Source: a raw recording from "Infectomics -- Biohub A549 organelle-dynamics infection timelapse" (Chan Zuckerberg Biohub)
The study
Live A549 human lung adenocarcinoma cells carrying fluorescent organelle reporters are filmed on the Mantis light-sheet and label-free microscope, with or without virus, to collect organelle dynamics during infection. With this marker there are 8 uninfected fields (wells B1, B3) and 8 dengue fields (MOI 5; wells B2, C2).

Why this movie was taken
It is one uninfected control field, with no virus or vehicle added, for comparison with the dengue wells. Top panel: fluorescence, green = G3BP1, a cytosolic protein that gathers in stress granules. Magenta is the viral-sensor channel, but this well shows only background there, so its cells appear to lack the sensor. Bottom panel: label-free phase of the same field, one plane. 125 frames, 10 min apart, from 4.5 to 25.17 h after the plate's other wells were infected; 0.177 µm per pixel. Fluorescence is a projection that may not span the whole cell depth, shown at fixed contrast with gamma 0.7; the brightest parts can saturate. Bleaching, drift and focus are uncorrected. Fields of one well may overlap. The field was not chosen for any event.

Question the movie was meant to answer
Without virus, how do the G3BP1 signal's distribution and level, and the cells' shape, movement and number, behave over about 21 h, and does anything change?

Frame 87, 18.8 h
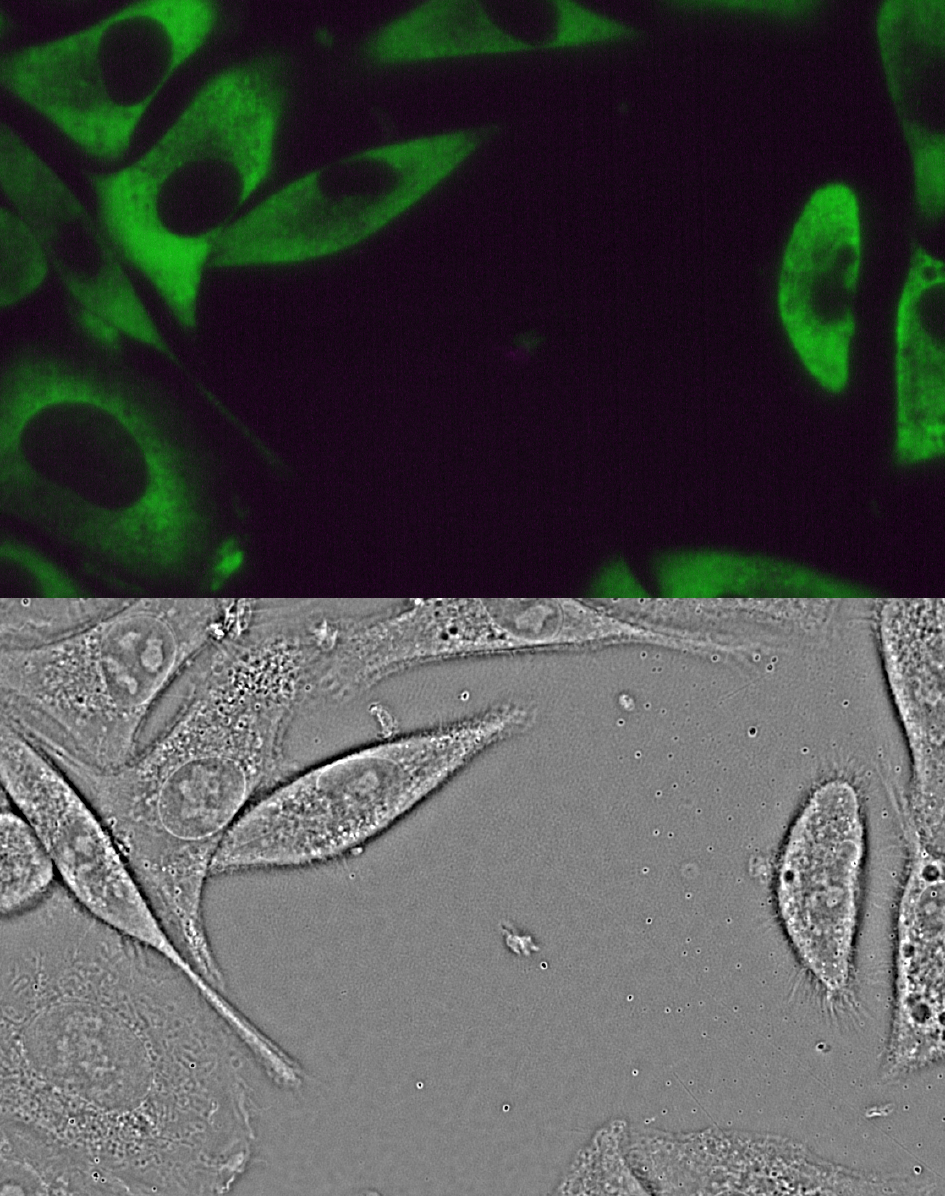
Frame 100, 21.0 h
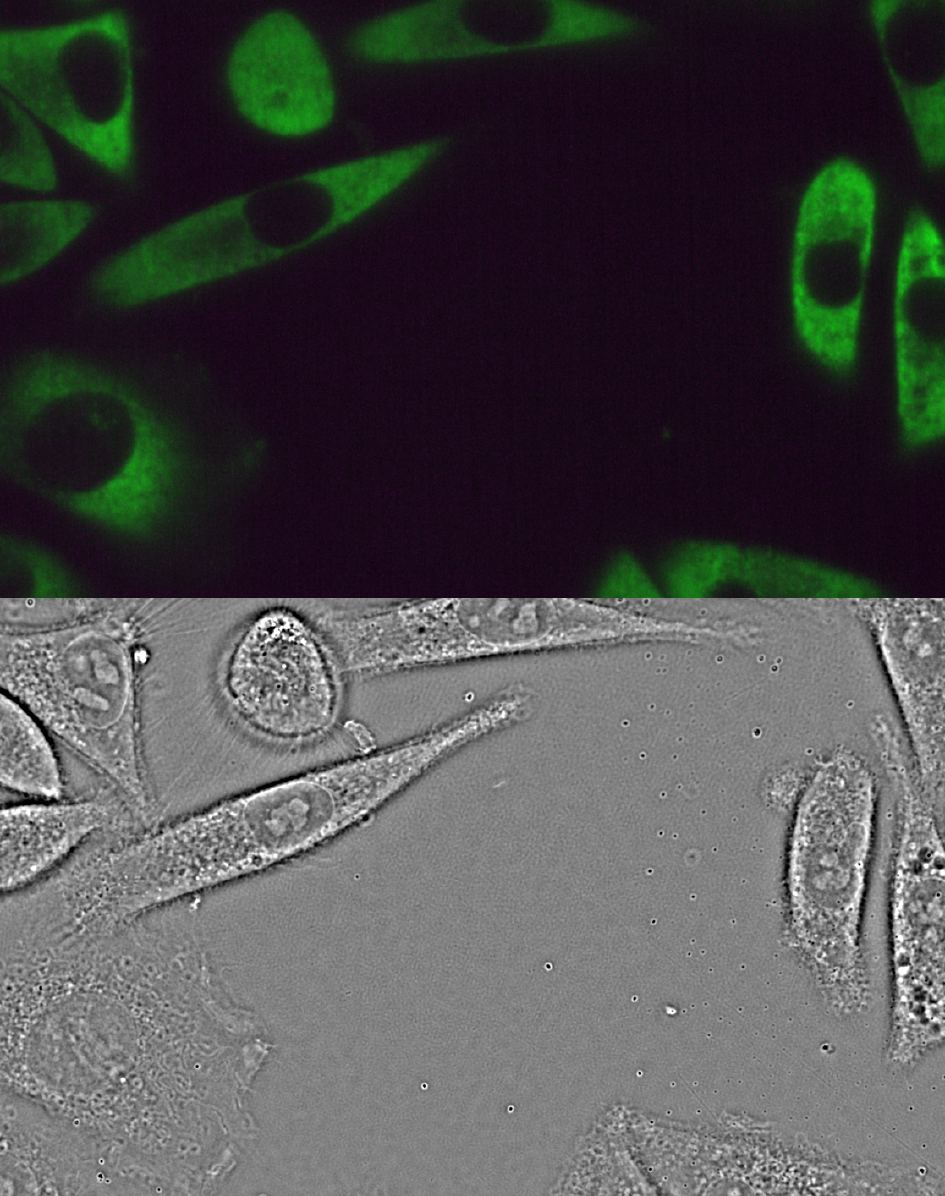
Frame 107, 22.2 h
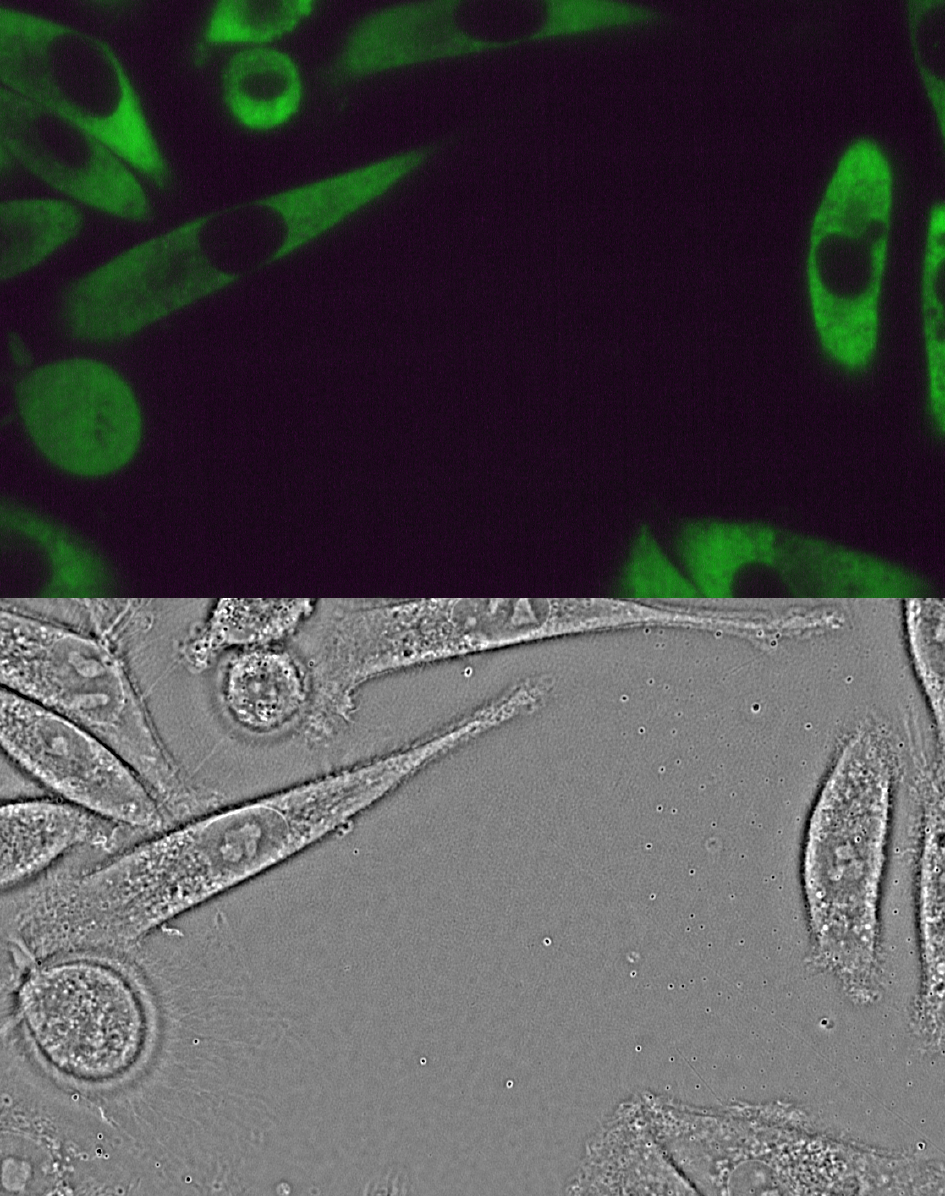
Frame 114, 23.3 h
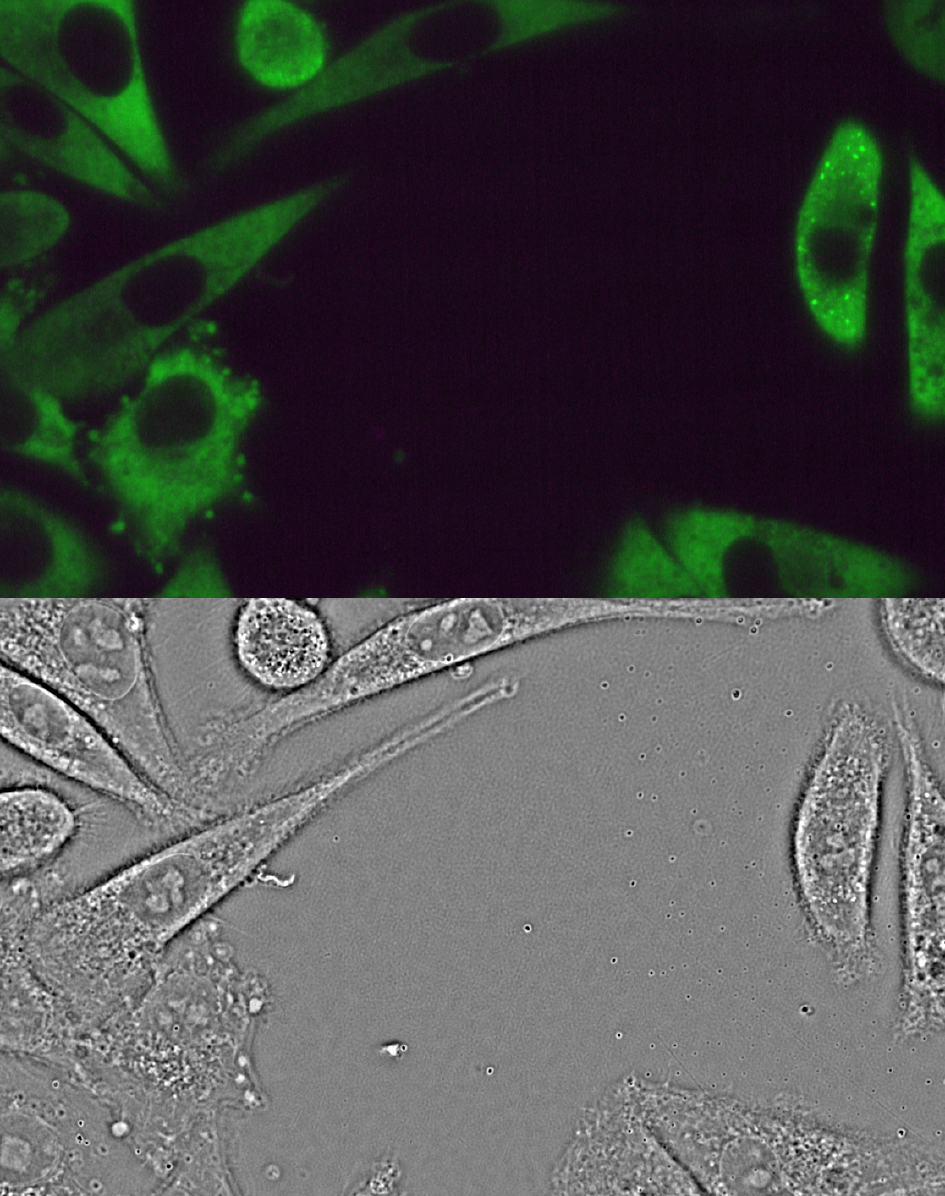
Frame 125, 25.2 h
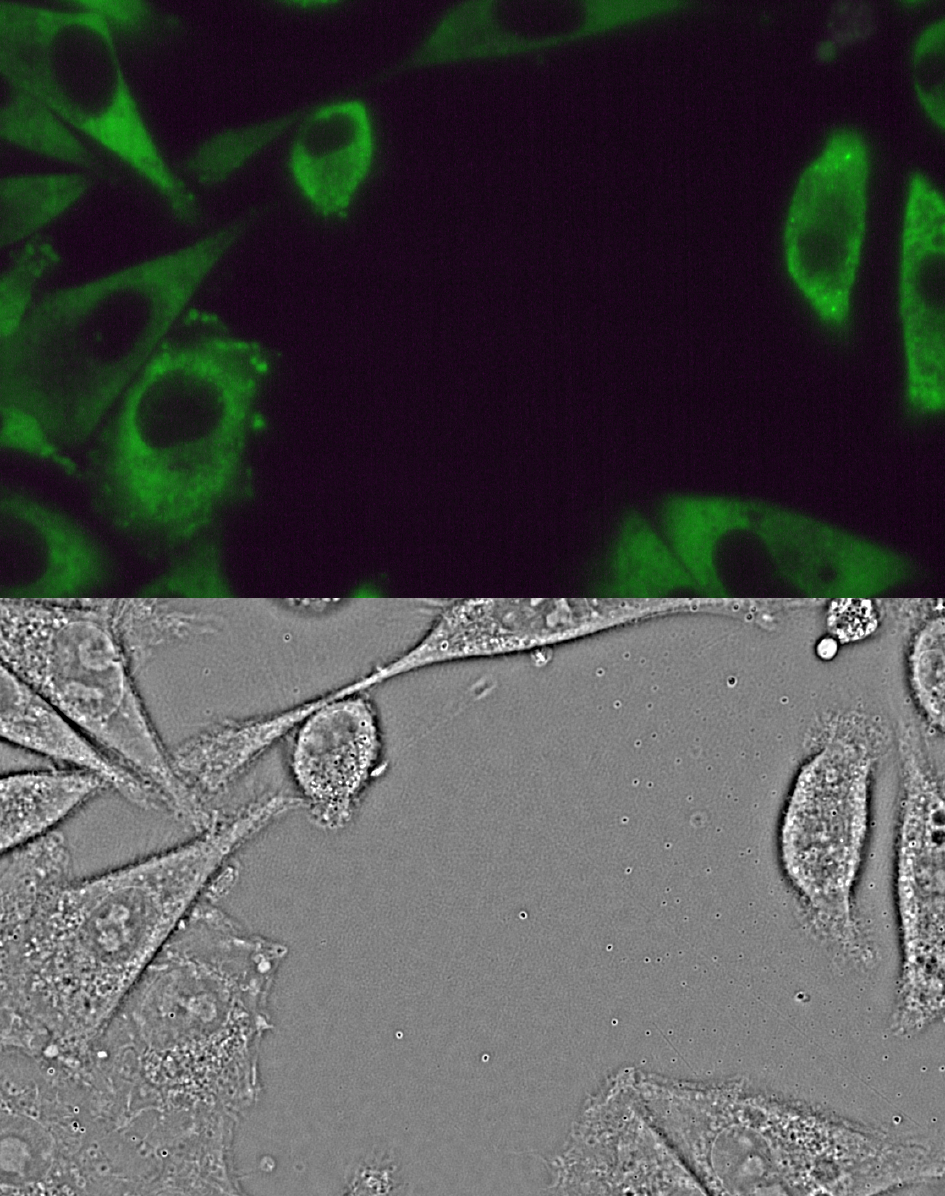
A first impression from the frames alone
G3BP1 puncta appear in one uninfected cell after about 19 h of imaging, then partly fade. Seen: the cytoplasm is nearly smooth until about 23.2 h. By 23.3 h it holds about 15-20 puncta, which peak at 23.8-24.0 h; about ten softer ones remain at 25.2 h. No other cell develops a similar field of puncta. Established: G3BP1 condenses into stress granules when translation stalls, and high G3BP1 levels make condensation easier. Inference: high expression may have put this cell near the threshold, so that a small metabolic or light stress tipped it over. The same cell showed a recurrent perinuclear spot from the start. If this is common in bright reporter cells, it sets the false-positive rate for the dengue comparison. The fading is less certain because this cell's own nuclear void also blurs late on.

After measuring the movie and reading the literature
Uninfected cells can sprout stress-granule-like dots
Three uninfected lung cancer cells, in two of five films examined, formed bright G3BP1 dots late in a 21-hour recording; one of the three clearly cleared them, and what caused them was not tested.

What cannot be settled comes first: no second granule marker, drug test or z-stack exists here, so whether these dots are stress granules, and what set them off, is untested.

G3BP1 is diffuse until translation stalls, when it condenses with RNA into stress granules (established knowledge). The first reader saw one bright uninfected cell fill with dots and suggested its high reporter level had put it near the threshold.

The dots are there. The cell is smooth at frame 110, faintly dotted at 112 and full of dots at 113-116. Spots over 25% above local background rise from 0-19 on printed earlier frames to 33-34, and the bright tail grows while noise hardly changes. Magenta shows nothing. The step is less clean by other measures: weak-spot counts do not move, skewness crept up slightly from about frame 100, and diffuse signal does not drop at onset. The fading is not secure, since this cell alone dims by about 30% and its nuclear void blurs.

Each frame is a projection of limited depth, so a shift of the slice within this cell could have contributed, and probably did to the fading. The same blur at frames 62 and 66 revealed no dots. There is no averaging over time and the whole movie was used.

It repeats in two cells of one other uninfected field, in another well: 3 cells in 2 of 5 uninfected movies. One is smooth to frame 105, dotted at 107, coarser at 109-111 and nearly clean by 120-124, its nucleus sharp throughout. The other begins at about 101-104, just after its neighbour breaks up, and keeps its dots. So reversal is clear in 1 of 3. The three negative movies are weak evidence, because the automatic scan's printed list missed one cell that is plain by eye. The opened dengue field shows similar dots in several cells.

Brightness does not rank these cells well: the main cell is in its field's top decile, the other two lie just below and just above their field's 75th percentile. High reporter level therefore looks unnecessary, on three cells. It may still help.

I put sporadic stress-granule-like condensation at about 65%. Light exposure, ageing culture and nearby death are possible triggers, none tested; three late onsets prove no clustering. The record has no paper. The nearest result I opened is paracrine granules in uninfected bystander cells (PMC8976915), which need signals from infected cells. What may be new is only the live timing of untriggered episodes, after a short search. The practical point is a caution: a few dotted cells late in a film do not by themselves show infection.

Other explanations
1. Depth shift of the limited projection, main cell: about 20%. For: void blur, cell-specific dimming, dots along the outline. Against: similar blur at f62 and f66 without dots; void still fairly sharp at f113-116. For B3a about 5%: nucleus stays sharp and similar in size.
2. Autofluorescent lysosomes: about 5-10%. Against: magenta blank in B1; in B3 magenta bodies were there before and after, with correlation near 0. Green-only autofluorescence is not excluded.
3. Vesicles or RNA-free reporter aggregates: about 10-15%. Not testable here; clearance in B3a argues weakly against aggregates.
4. Dying cells: possible for B3b, whose neighbour had broken up by f100, just before onset; not B3a, which stays intact to f124.
5. Stray infection of control wells: under 3%; no infection readout in B1.

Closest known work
Nearest opened: PMC8976915 (passages). Uninfected bystander cells near calicivirus-infected cells, or given virus-free supernatant from them, form G3BP1 'paracrine granules' with faster disassembly than arsenite granules. Same: reversible G3BP1 foci in uninfected cells. Differs: trigger is infected-cell supernatant; here control wells received none. Left as new: only the live timing of untriggered episodes in 3 untreated cells.
PMC13497286 (passages): virus-specific stress granules; infected cells; no spontaneous rate in the passages read.
PMC13036192 (abstract): G3BP1 overexpression alone can drive granules; supports the first reader's idea in general.
PMC11185092, PMC6826007 (abstracts): GFP-G3BP1 knock-in reporters under stress.
PMC12738901, PMC11567556 (abstracts): phototoxicity in live imaging.

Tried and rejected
The first spot counter was swamped by edge signal. A check failed on segmentation. Whole-field density does not separate the fields with dotted uninfected cells from those without, though it rises 2.4 to 10.3 per 10,000 pixels in the dengue field. The cluster scan returned mostly edges, nuclear rims and debris, and its printed list missed B3a. Unresolved hits: specks at the right edge of field_B_3_001001 (f105-107) and in upper-right cells of field_B_3_000000 (f5-89, mostly rims on the thumbnails); not followed up. A suspected top-left cell in field_B_3_000000 was only mottled. Total cells were not counted, so there is no per-cell rate. Three dengue fields were not opened (limit of five).

